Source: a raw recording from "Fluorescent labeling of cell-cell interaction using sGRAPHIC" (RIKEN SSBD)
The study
SGRAPHIC is a split-GFP system designed to label the neighbours of cancer cells. Mouse cancer cells secrete a C-terminal GFP fragment (sC-GR); tissue-resident cell lines display a GPI-anchored N-terminal fragment (N-GR) on their surface. GFP fluoresces only where the two fragments join.

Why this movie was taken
It is one of three live co-cultures filmed to follow the labelling over time; the set pairs MC-38 or E0771 cancer cells with NIH3T3 fibroblasts or AML12 hepatocyte-line cells. Here MC-38 colon cancer cells (sC-GR) are with AML12 cells (N-GR); these identities are partly inferred from file names. Blue: H2B-Azurite, MC-38 nuclei. Red: H2B-mCherry, AML12 nuclei. Green: reconstituted GFP. Single merged confocal view, 512 x 512 pixels, pixel size unknown; 172 frames, 10 min apart, 0 to 28 h 30 min after imaging began. Mixing ratio and delay since mixing are unknown; no stimulus is recorded. Single plane or projection is not recorded. Frames are smoothed with fixed contrast per channel, without registration or bleach correction; the brightest areas are saturated. Blue and green are weak, and faint diffuse haze may be background.

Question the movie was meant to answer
Where and when is GFP signal seen relative to the two cell types, does it change over time, and how do the cells behave meanwhile?

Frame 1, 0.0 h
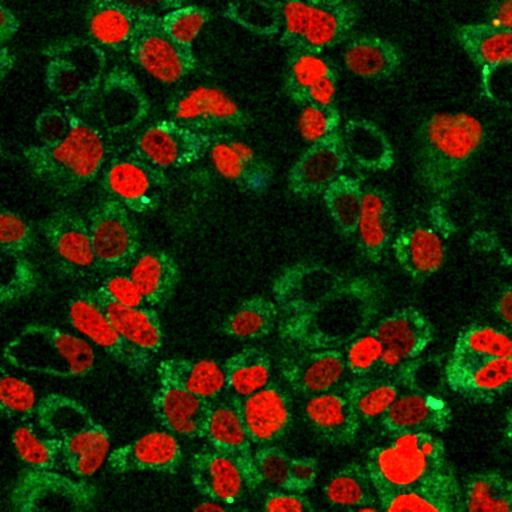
This co-culture is a contact reporter split between two cell types. MC-38 colon cancer cells secrete one GFP fragment, and AML12 hepatocyte-line cells hold the complementary fragment on their outer membrane by a GPI anchor. Neither half fluoresces alone, so GFP should mark AML12 cells that have captured the cancer cells' fragment. Because that fragment is secreted, capture need not require direct contact. The movie asks where and when this labelling arises, and whether it stays near MC-38 cells.

AML12 cells dominate this field as loosely packed clusters with gaps between them. Their H2B-mCherry varies widely, and several nuclei are lobed or paired, suggesting a population of mixed ploidy or nuclear shape. MC-38 cells are hard to identify: Azurite gives only a faint patch beside one AML12 cell. Cells with dark nuclei could be weakly labelled MC-38 or AML12 cells lacking mCherry.

Weak green signal already surrounds most AML12 nuclei, grainy and mostly cytoplasmic rather than confined to cell borders. It also rings cells without mCherry, is no weaker far from the Azurite patch than near it, and shows in the Azurite channel too. Most of it is therefore probably the cells' own autofluorescence rather than reconstituted GFP. A few cells carry much brighter puncta or patches, but these also appear in both channels and are weak candidates for GFP. Nothing here shows that labelling began before imaging.

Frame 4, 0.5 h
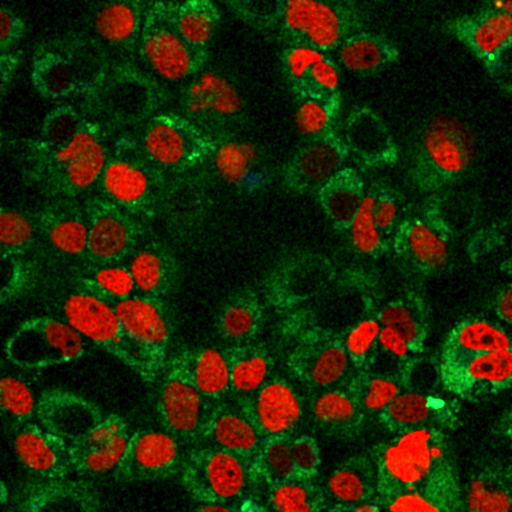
The AML12 layer is shifting and repacking, with no sign of gaining label. Its cytoplasmic green signal shows no clear rise in half an hour and still appears in the Azurite channel as well, so it is probably mostly autofluorescence and any capture of the MC-38 fragment is not yet detectable. Beside one AML12 nucleus, the brightest patch keeps its place and shape as a hard-edged rod that fluoresces in both channels; debris stuck to the cell explains that better than clustered GFP on the membrane. Smaller puncta are less constant: one beneath an AML12 nucleus is gone by 0.3 h, perhaps carried out of the optical plane by vesicle traffic.

Some nuclei noted as lobed are probably neighbours overlapping in depth. A small bulge under a dim nucleus becomes a distinct oval nucleus within minutes, too quickly for growth, so cell movement or focus drift must have exposed it. Azurite remains a faint patch beside the same AML12 cell, and nearby AML12 cells are not visibly greener, giving no evidence yet for labelling concentrated around MC-38.

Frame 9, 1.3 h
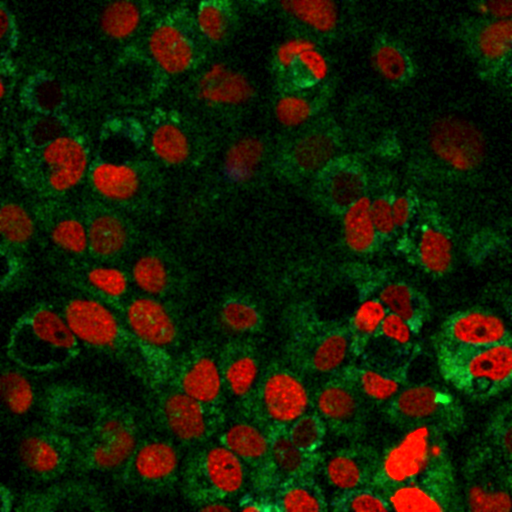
AML12 cells gain no GFP here; the whole layer dims instead. Green signal around nuclei far from the Azurite patch falls by about a third, and many mCherry nuclei dim with it, as focus drift or bleaching would produce. A small rise in label could be hidden under that loss. An upper-left AML12 cell loses the beaded signal along its edge by 0.8 h and later shows puncta on its other side, which fits vesicle traffic or a cell edge leaving the plane. Beside it, a cell with an mCherry-negative nucleus comes into view from 0.8 h, surrounded by coarse green patches. Another ringed dark nucleus fades elsewhere, so movement in depth probably explains both. The rings also show in the Azurite channel, so they are probably autofluorescent and cannot tell whether these are AML12 cells lacking visible mCherry or unlabelled MC-38 cells.

The brightest deposit stays beside the same AML12 nucleus, so it is attached to that cell. The Azurite patch now overlaps the edge of its mCherry-positive neighbour, suggesting an MC-38 cell lies against or above it, yet that neighbour gains no GFP.

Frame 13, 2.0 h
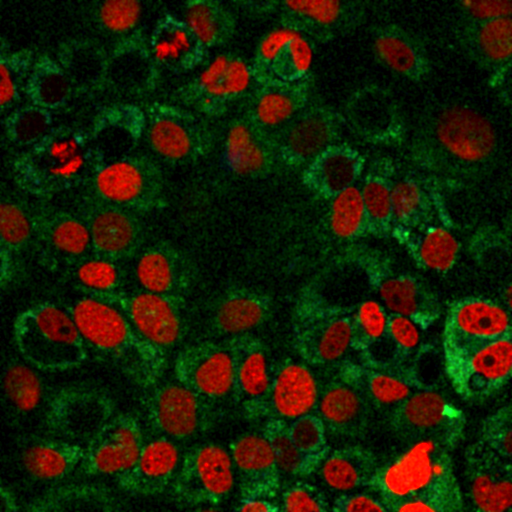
Two AML12 cells have entered mitosis, so the layer is proliferating before any clear labelling. Both still have smooth interphase nuclei at 1.5 h. By 1.7 h H2B-mCherry is coarsely clumped as chromatin condenses, and by 1.8 h the upper cell's chromosomes form a ring, typical of prometaphase. By 2.0 h both chromosome sets are compact but irregular, with no sister separation, so they are probably still congressing. The near-synchrony may be chance. In the left cell, both lobes condensed together, favouring one lobed or paired nucleus in a single cell over the overlapping neighbours I suggested for such shapes.

In the upper cell, grainy green signal now rings a dark zone around the chromosomes. This fits vesicles being kept out of the forming spindle. The grains also show in the Azurite channel, so they are probably autofluorescent rather than captured GFP. Elsewhere, the bright deposit stays with its AML12 nucleus, and the cell beside the Azurite patch shows no more green than the rest of the layer.

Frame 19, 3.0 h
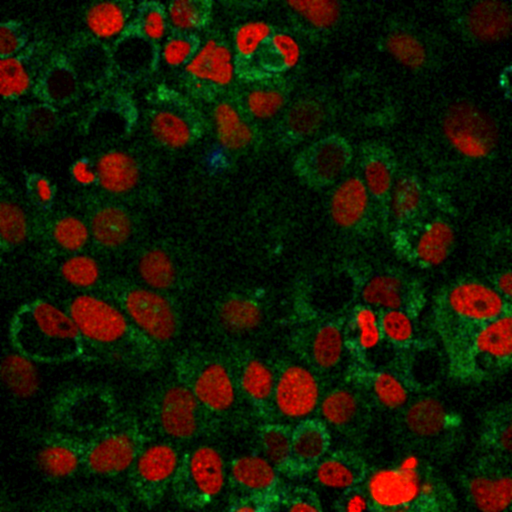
Both mitotic AML12 cells have now divided, partitioning their cytoplasm and its grainy vesicles between daughters. The upper cell separates its sister chromatids by about 2.3 h. The left cell aligns its chromosomes in a single plate from 2.2 to 2.5 h and separates them by 2.7 h, so it divides as one cell with a bipolar spindle. By 3.0 h the four daughter nuclei are small, bright and still compact, and weak green signal borders them, most clearly in the upper pair. That signal is probably inherited autofluorescence, so it does not yet test whether captured GFP passes to daughters.

The Azurite patch has separated from its AML12 neighbour by 2.7 h and sits in the gap as a small, irregular body, either a motile MC-38 cell or a fragment of one. A trace of green touches it. The neighbour it had overlapped is now at most slightly greener than distant AML12 cells.

The brightest deposit shrinks and dims, and the brightest green pair of AML12 nuclei loses its surrounding signal while the nuclei stay bright. Focus drift is the likeliest cause, since both signals are broad-spectrum. Bright puncta also appear at the field's edge, probably on an arriving cell.

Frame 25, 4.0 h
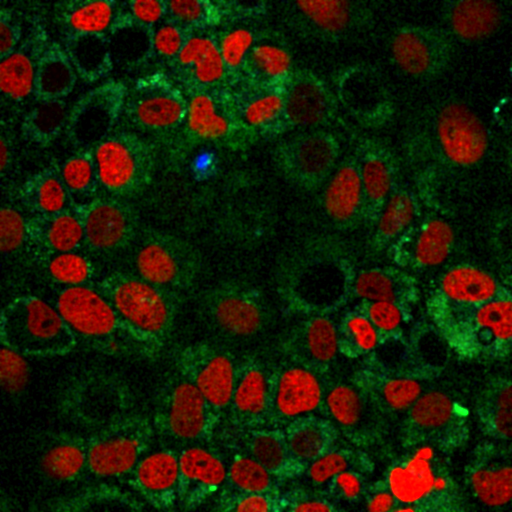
The first hint of local labelling appears: the AML12 cell that the MC-38 cell had overlapped until about 2.5 h is now greener than the layer. Its perinuclear cytoplasm matches distant AML12 cells at 2.3 h but is about 1.6 times as bright by 3.7 to 4.0 h, and its neighbour follows. Part of this also shows in the Azurite channel, and the layer sharpens by 4.0 h, so improved focus contributes.

The Azurite-positive body now looks more like a small MC-38 cell only loosely held in the gap. It brightens to 3.5 h, nearly vanishes by 3.8 h and returns strongly at 4.0 h while barely moving sideways, so it is probably drifting through the optical plane. Green grains travel with it. Because MC-38 cells lack N-GR, these may be autofluorescent vesicles beside its nucleus or membrane captured from AML12 cells. A nearby AML12 cell shows puncta beside its nucleus from about 3.3 h that persist.

The left daughters' nuclei swell and round up as chromatin decondenses, completing mitotic exit. In the upper group, a green-ringed body indenting AML12 nuclei disappears after 3.3 h, perhaps a vacuole or overlying cell.

The brightest deposit recovers by 3.2 h, so its earlier dimming was focus.

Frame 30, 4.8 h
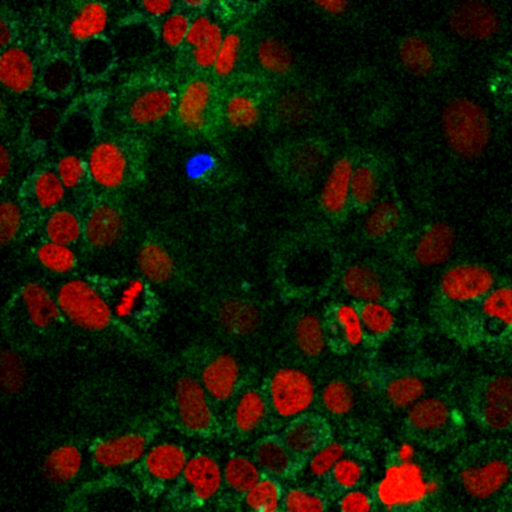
Local labelling is now building up. The AML12 cell next to the gap, the one the MC-38 cell had overlapped, rises to about twice the green of distant AML12 cells by 4.3 h and holds there to 4.8 h, and the cell beside it also exceeds the layer. The distant layer stays flat and the gain is not matched in the Azurite channel, so reconstituted GFP explains it better than focus or autofluorescence.

A third AML12 cell has entered mitosis, reaching an aligned metaphase plate within about 40 minutes. Its H2B-mCherry coarsens at 4.2 h as chromatin condenses. By 4.3 h the chromosomes are scattered in a ragged prometaphase mass, and stragglers are still congressing at 4.5 h. A single plate forms by 4.7 h and remains unseparated at 4.8 h. Green puncta encircle the chromosomes but stay out of the central zone, supporting the idea that the spindle excludes vesicles; they are probably autofluorescent.

The MC-38 cell shows only faint Azurite from 4.2 to 4.7 h, then a compact, smooth oval nucleus at 4.8 h, making a cell fragment less likely. Several AML12 nuclei and the brightest deposit dim in that same frame, so a focus shift probably exposed a nucleus lying at another height. Weak green grains persist beside it even when Azurite is faint.

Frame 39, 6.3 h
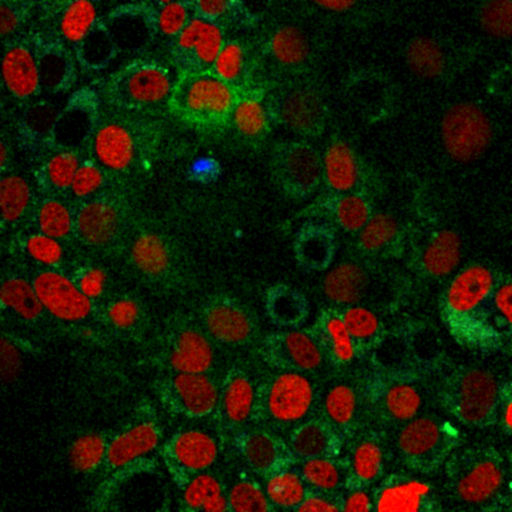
GFP in the AML12 cell beside the gap keeps rising and reaches the cell surface: from about 2.1 times the distant layer at 5.0 h it climbs to about 2.6 times by 6.3 h. From 5.7 h its border becomes sharply outlined and stays so, suggesting label at or near the plasma membrane, where N-GR is displayed. Its signal is nearly absent from the Azurite channel, unlike the grainy green elsewhere. The cell beside it reaches almost twice the layer. Both lie close to the MC-38 cell without visibly touching it now, which would suit capture of a secreted fragment; slow fluorophore formation after capture, known for other split GFPs [PMC6342966], could also delay signal from the earlier overlap. A pair of nuclei far to the right also brightens beneath one nucleus, but in both channels, so that is probably autofluorescence.

The third mitotic AML12 cell has divided: its plate is seen more face-on at 5.0 h, its chromatids have separated by 5.3 h, and its daughter nuclei are rounding up by 6.3 h.

A green-ringed, mCherry-negative cell in the centre also divides. It contracts by 5.7 h, narrows at the waist by 6.0 h and becomes two ringed daughters by 6.3 h. This cell is therefore alive; its ring, also seen in the Azurite channel, does not identify its type.

The MC-38 cell still flickers in place, with green grains attached.

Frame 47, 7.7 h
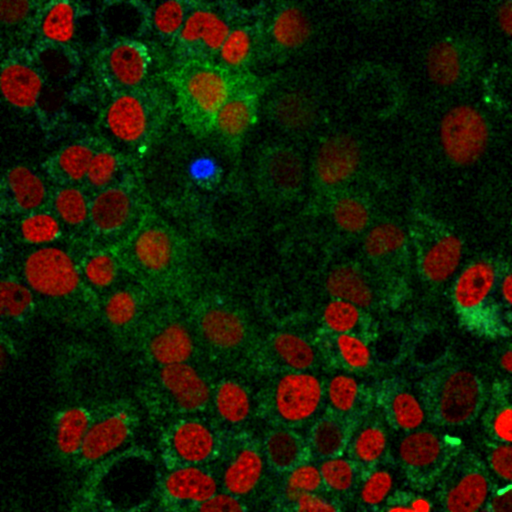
Labelling now looks regional: AML12 cells around the MC-38 cell carry more signal than most of the layer. The brightly labelled cell loses the crisp outline I described at 6.3 h, and by 7.5 h signal spreads over it and its neighbour, reaching toward the MC-38 cell. That fits GFP on the cells' upper or lower membranes, or internalised, but a changed focal level could also broaden it. On the gap's left side, another AML12 cell rises from the level of the distant layer at 6.3 h to about 1.4 times it by 7.5 to 7.7 h, with diffuse signal and a faint outline, making it a third candidate for capturing secreted fragment. Signal in these cells appears purer in the GFP channel than the rings around mCherry-negative nuclei, which also show faintly in the Azurite channel, so those rings are probably mostly autofluorescence.

The MC-38 nucleus shrinks to a small cap at 6.7 to 7.0 h, appears as a broad oval at 7.2 h, then narrows again, still probably moving through focus. The two ringed daughters fade by 7.5 h, perhaps respreading out of plane.

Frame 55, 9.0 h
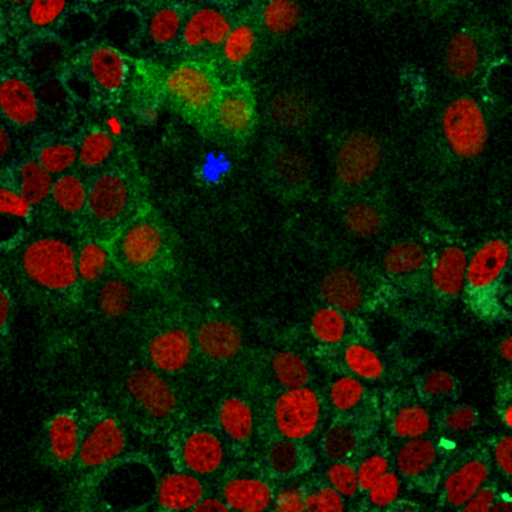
The MC-38 cell has entered mitosis, which shows that it is alive and cycling while its neighbours are labelled. Its H2B-Azurite nucleus is compact at 8.5 h, becomes a round set of condensed threads by 8.8 h, and gathers into a lobed prometaphase mass by 9.0 h. Faint green grains persist around it.

AML12 cells also keep cycling. One near the gap goes from an interphase nucleus at 7.8 h to a chromosome ring at 8.2 h and a plate by 8.3 h. By 8.8 h only a small chromatin mass remains, probably one daughter set with its sister out of plane. A dim AML12 cell at lower right also divides, leaving two small nuclei.

The gap's left AML12 cell regains a sharper, branching border by 8.8 to 9.0 h and now shows about 1.5 times the distant layer's green, strengthening it as a candidate for surface GFP. The brightly labelled cell extends toward its upper-left neighbour from 8.2 h, so label spreads there at least partly by cell-shape change.

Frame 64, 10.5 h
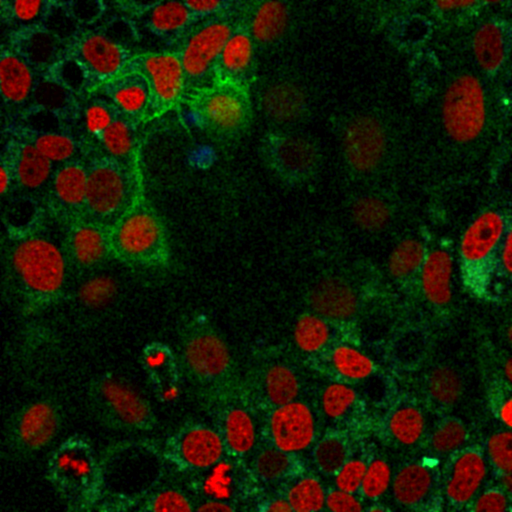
The labelled AML12 cells beside the gap are changing shape, and this now makes surface GFP much more convincing. A thread-like process reaches from the bright pair toward the MC-38 cell by 9.5 to 9.7 h and persists. As the two cells draw apart, fine labelled fibres span the space between them by 10.3 h, probably retraction fibres or filopodia. The gap's left AML12 cell also gains a sharply outlined edge running up the gap margin by 10.0 h. Such thin, membrane-rich structures fit GPI-anchored N-GR carrying GFP; this is mainly remodelling, so new capture is still unproven.

The MC-38 cell leaves focus by 9.5 h, hiding its division. Two faint Azurite bodies at 10.5 h, one by the bright cell, could be daughters.

The missing AML12 sister nucleus appears by 9.3 h, supporting the out-of-plane division suggested earlier. Another AML12 cell condenses its chromosomes by 9.7 h, forms a plate by 10.0 h and separates them by 10.5 h, while two more enter mitosis.

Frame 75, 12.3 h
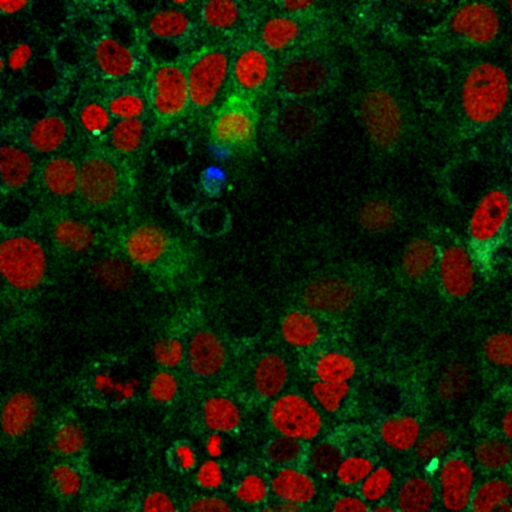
The MC-38 cell has probably completed its mitosis. By 10.7 h two small Azurite bodies lie a little over one nuclear diameter apart, as sister chromatin sets would. The lower one grows into a notched nucleus by 11.2 h that, in section, is as large as a typical interphase section before mitosis. The upper one abuts the brightly labelled AML12 cell, stays blurred and fades by 12.2 h, probably a sister leaving the plane. The lower profile shrinks to a cap beside a grainy greenish area by 12.3 h; because such grains accompanied the cell before mitosis, the plane is probably cutting the nucleus at its edge and the cytoplasm beside it. Azurite is too bright to show chromatin texture, so a compacted nucleus is not excluded. Two ring-bordered dark compartments also emerge beside the MC-38 cell, perhaps mCherry-negative cells or blebs.

That AML12 cell loses the fibres to its neighbour by 11.2 h and contracts, concentrating its GFP on the side away from the MC-38 cell. The gap's left AML12 cell loses its crisp edge and spreads a diffuse labelled sheet into the gap. Both changes redistribute membrane, so they do not prove new capture.

AML12 proliferation continues: one nucleus goes from prophase at 11.2 h to separated chromatids at 12.0 h, and the earlier mitotic cells finish dividing.

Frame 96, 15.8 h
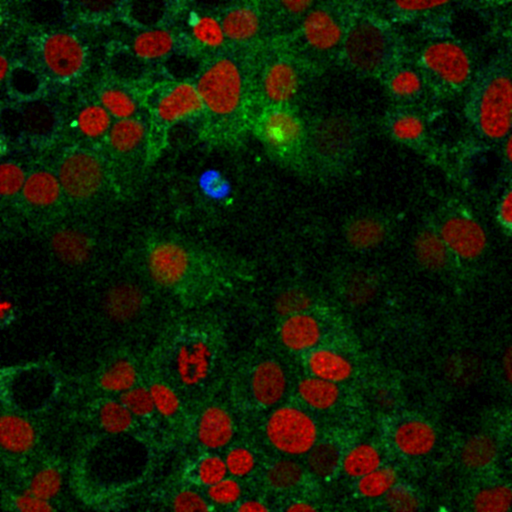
The best-labelled AML12 cells are rearranging GFP-bearing membrane. The bright cell beside the MC-38 lineage gathers signal into a tuft at 13.0 h, then spreads fine radial processes around itself by 13.5 to 14.0 h. From 14.7 h a compact spot strengthens over its nucleus, possibly labelled endosomes gathering there, though a membrane fold above the nucleus would look similar. Label also broadens across AML12 cells to its upper left, but spreading sheets could account for that without new capture. The gap's left cell pushes a fan-shaped sheet into the gap, with beaded fibres at its margin.

The MC-38 nucleus drifts in and out of the plane. Its Azurite shows as a cap or crescent against a round, grainy greenish zone to 14.7 h, disappears from about 14.8 to 15.5 h while that zone stays visible, and returns by 15.8 h as a broad, notched profile with mottled chromatin. This fits a living nucleus cupped around a cluster of autofluorescent vesicles and cut at different heights, rather than fragmenting chromatin.

AML12 cells keep dividing: one upper-right cell goes from condensed chromosomes at 14.7 h to separated sets at 15.3 h and rounded daughter nuclei at 15.8 h.

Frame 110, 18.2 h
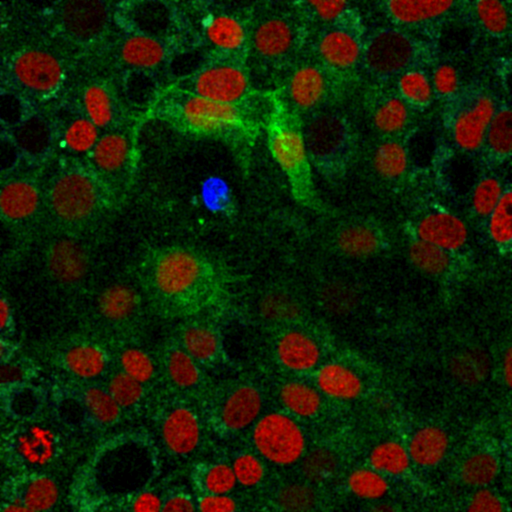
The GFP-labelled AML12 cells are stretching along the gap margin, forming a partial arch around the MC-38 cell without visibly touching it. The brightest cell becomes spindle-shaped and sends a broad process into the gap by 17.8 h. Its upper-left neighbour flattens and gains sharp labelled edges, with a bright line across its nucleus by 17.8 to 18.2 h, probably an overlapping membrane or cell border. The spot over the bright cell's nucleus becomes a streak by 17.0 to 17.3 h and then weakens, favouring a membrane fold over the endosome cluster I suggested. Concentrated edges could explain the brightening without new capture.

The gap's left AML12 cell draws its fan into a rounder skirt with radial fibres, consistent with surface GFP. The MC-38 nucleus is now in the plane throughout, as large as before its mitosis, notched around its greenish grains and mottled inside, so this is a living interphase cell.

Division elsewhere continues without that strong label: an upper-right AML12 cell goes from prometaphase at 16.7 h to a plate at 17.0 h and separated chromatids by 17.3 h.

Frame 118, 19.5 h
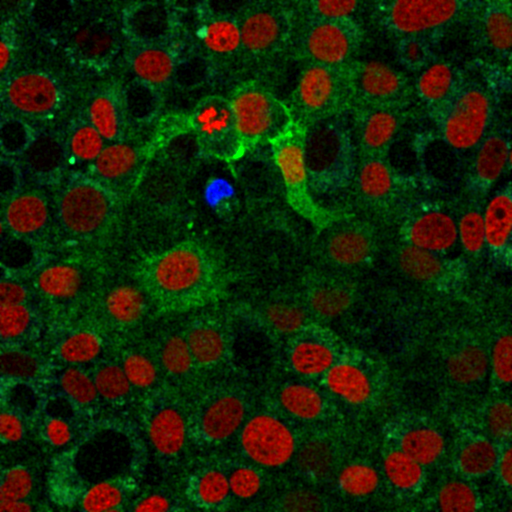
A cell within the GFP-labelled arch is entering mitosis, and its rounding offers the best view so far of label at the cell surface. Its AML12 nucleus is still intact at 19.0 h, coarsely condensed at 19.3 h and a ragged prometaphase mass by 19.5 h. A green rim now encloses a darker rounded interior, with a bright crescent on the gap side. This fits N-GR-bound GFP on the plasma membrane, although tightly apposed neighbours could supply part of the rim, and folded membrane could explain the crescent without new capture.

A labelled tongue pointing toward the MC-38 cell from about 18.3 h thins to a process ending close beside it by 19.2 to 19.3 h, then shortens by 19.5 h, probably a retraction fibre left as the cell rounds; contact is not clear. The spindle-shaped cell meanwhile flares its leading end into the gap.

The MC-38 nucleus stays kidney-shaped, its notch filled by greenish grains, with no sign of fragmentation. Elsewhere, the lower-left AML12 cell aligns its chromosomes by 18.3 to 18.7 h and separates them by 18.8 h.

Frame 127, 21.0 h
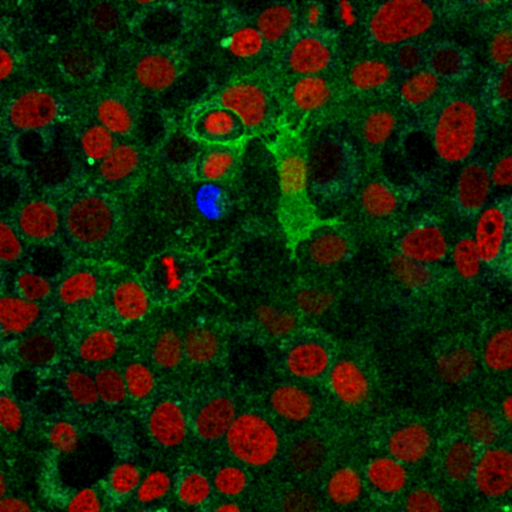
GFP in the best-labelled AML12 cells now behaves like plasma-membrane label, as two of them round and one completes division. The arch cell forms a ragged plate by 19.7 h, and by 20.3 h has two chromatin sets, each enclosed by its own rim; their nuclei are re-expanding by 21.0 h. The gap-side crescent seen at 19.5 h disperses, as folded membrane unfolding into the daughters' surfaces would. The daughter nearer the MC-38 cell almost touches it yet is the dimmer one. The other's doubled rim probably includes apposed neighbour membrane, so neither rim shows new capture.

The gap's left cell condenses its chromatin from 20.3 h. Its two clumps at 20.7 h were probably a prometaphase ring, since a single plate follows at 21.0 h. Its diffuse skirt becomes a thin outline with radiating retraction fibres, strongly supporting surface GFP over mainly internalised label.

The spindle-shaped cell broadens its spiky foot, and the MC-38 nucleus keeps its notched interphase form.

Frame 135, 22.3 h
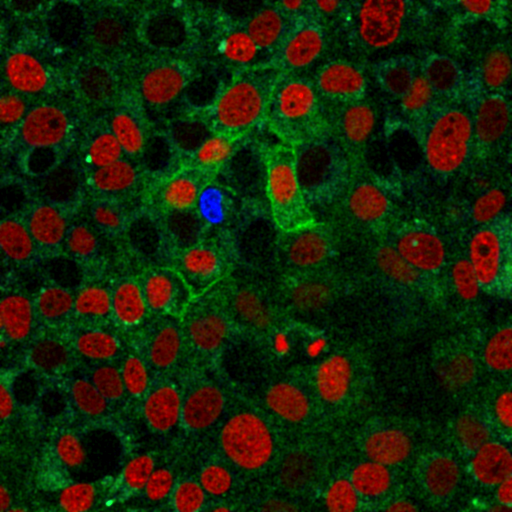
GFP on these AML12 cells follows the plasma membrane through division and respreading. The gap's left cell separates its chromatids by 21.2 h, and by 21.5 h each daughter has its own labelled rim. Its retraction fibres disappear as the daughters spread by 21.8 h, leaving a sharp labelled border between them. The spindle-shaped cell changes from an evenly labelled body with a muted nucleus to a bright nucleus inside a thin outline by 22.2 to 22.3 h. Imaging through mid-height rather than along a membrane sheet would explain this, so the weaker interior need not mean lost GFP.

The arch daughters lose their rounded rims and elongate. The lower one lies against the MC-38 nucleus by 22.2 h, apparently touching it, and its border is clearer, but spreading could produce this without new capture. The Azurite nucleus is kidney-shaped with dark internal spots, as a living interphase nucleus with nucleoli would be.

Two weakly labelled AML12 cells also go from condensed chromosomes at 21.5 h to separated sets by 22.2 h.

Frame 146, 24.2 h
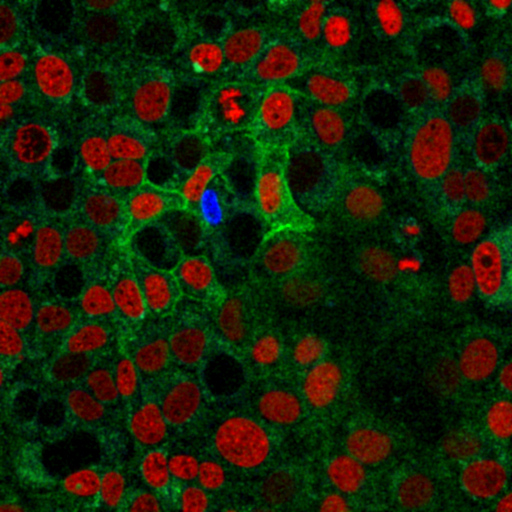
The labelled AML12 cells are settling into an epithelium-like network around the MC-38 cell, with GFP drawing out their shared borders. The lower arch daughter, diffusely labelled at 22.3 h, has a crisp outline by 23.0 h and sends a process down past an mCherry-negative cell from 23.3 h. By 24.2 h its label appears to meet the borders of the gap's left daughters. Spreading and apposed membranes can explain this, but capture by the mCherry-negative cells the label encloses is also possible.

The lower daughter's nucleus draws away from the MC-38 nucleus while its sister's moves down against it. Neither cell brightens clearly, so contact brings no visible burst of labelling. The MC-38 nucleus loses its notch and narrows to a textured oval, probably squeezed as neighbours close in.

The spindle-shaped cell regains diffuse interior signal from 23.0 h, supporting focal height over GFP loss. Its upper-left neighbour condenses chromatin at 23.8 h and has a ragged, congressing chromosome mass by 24.2 h.

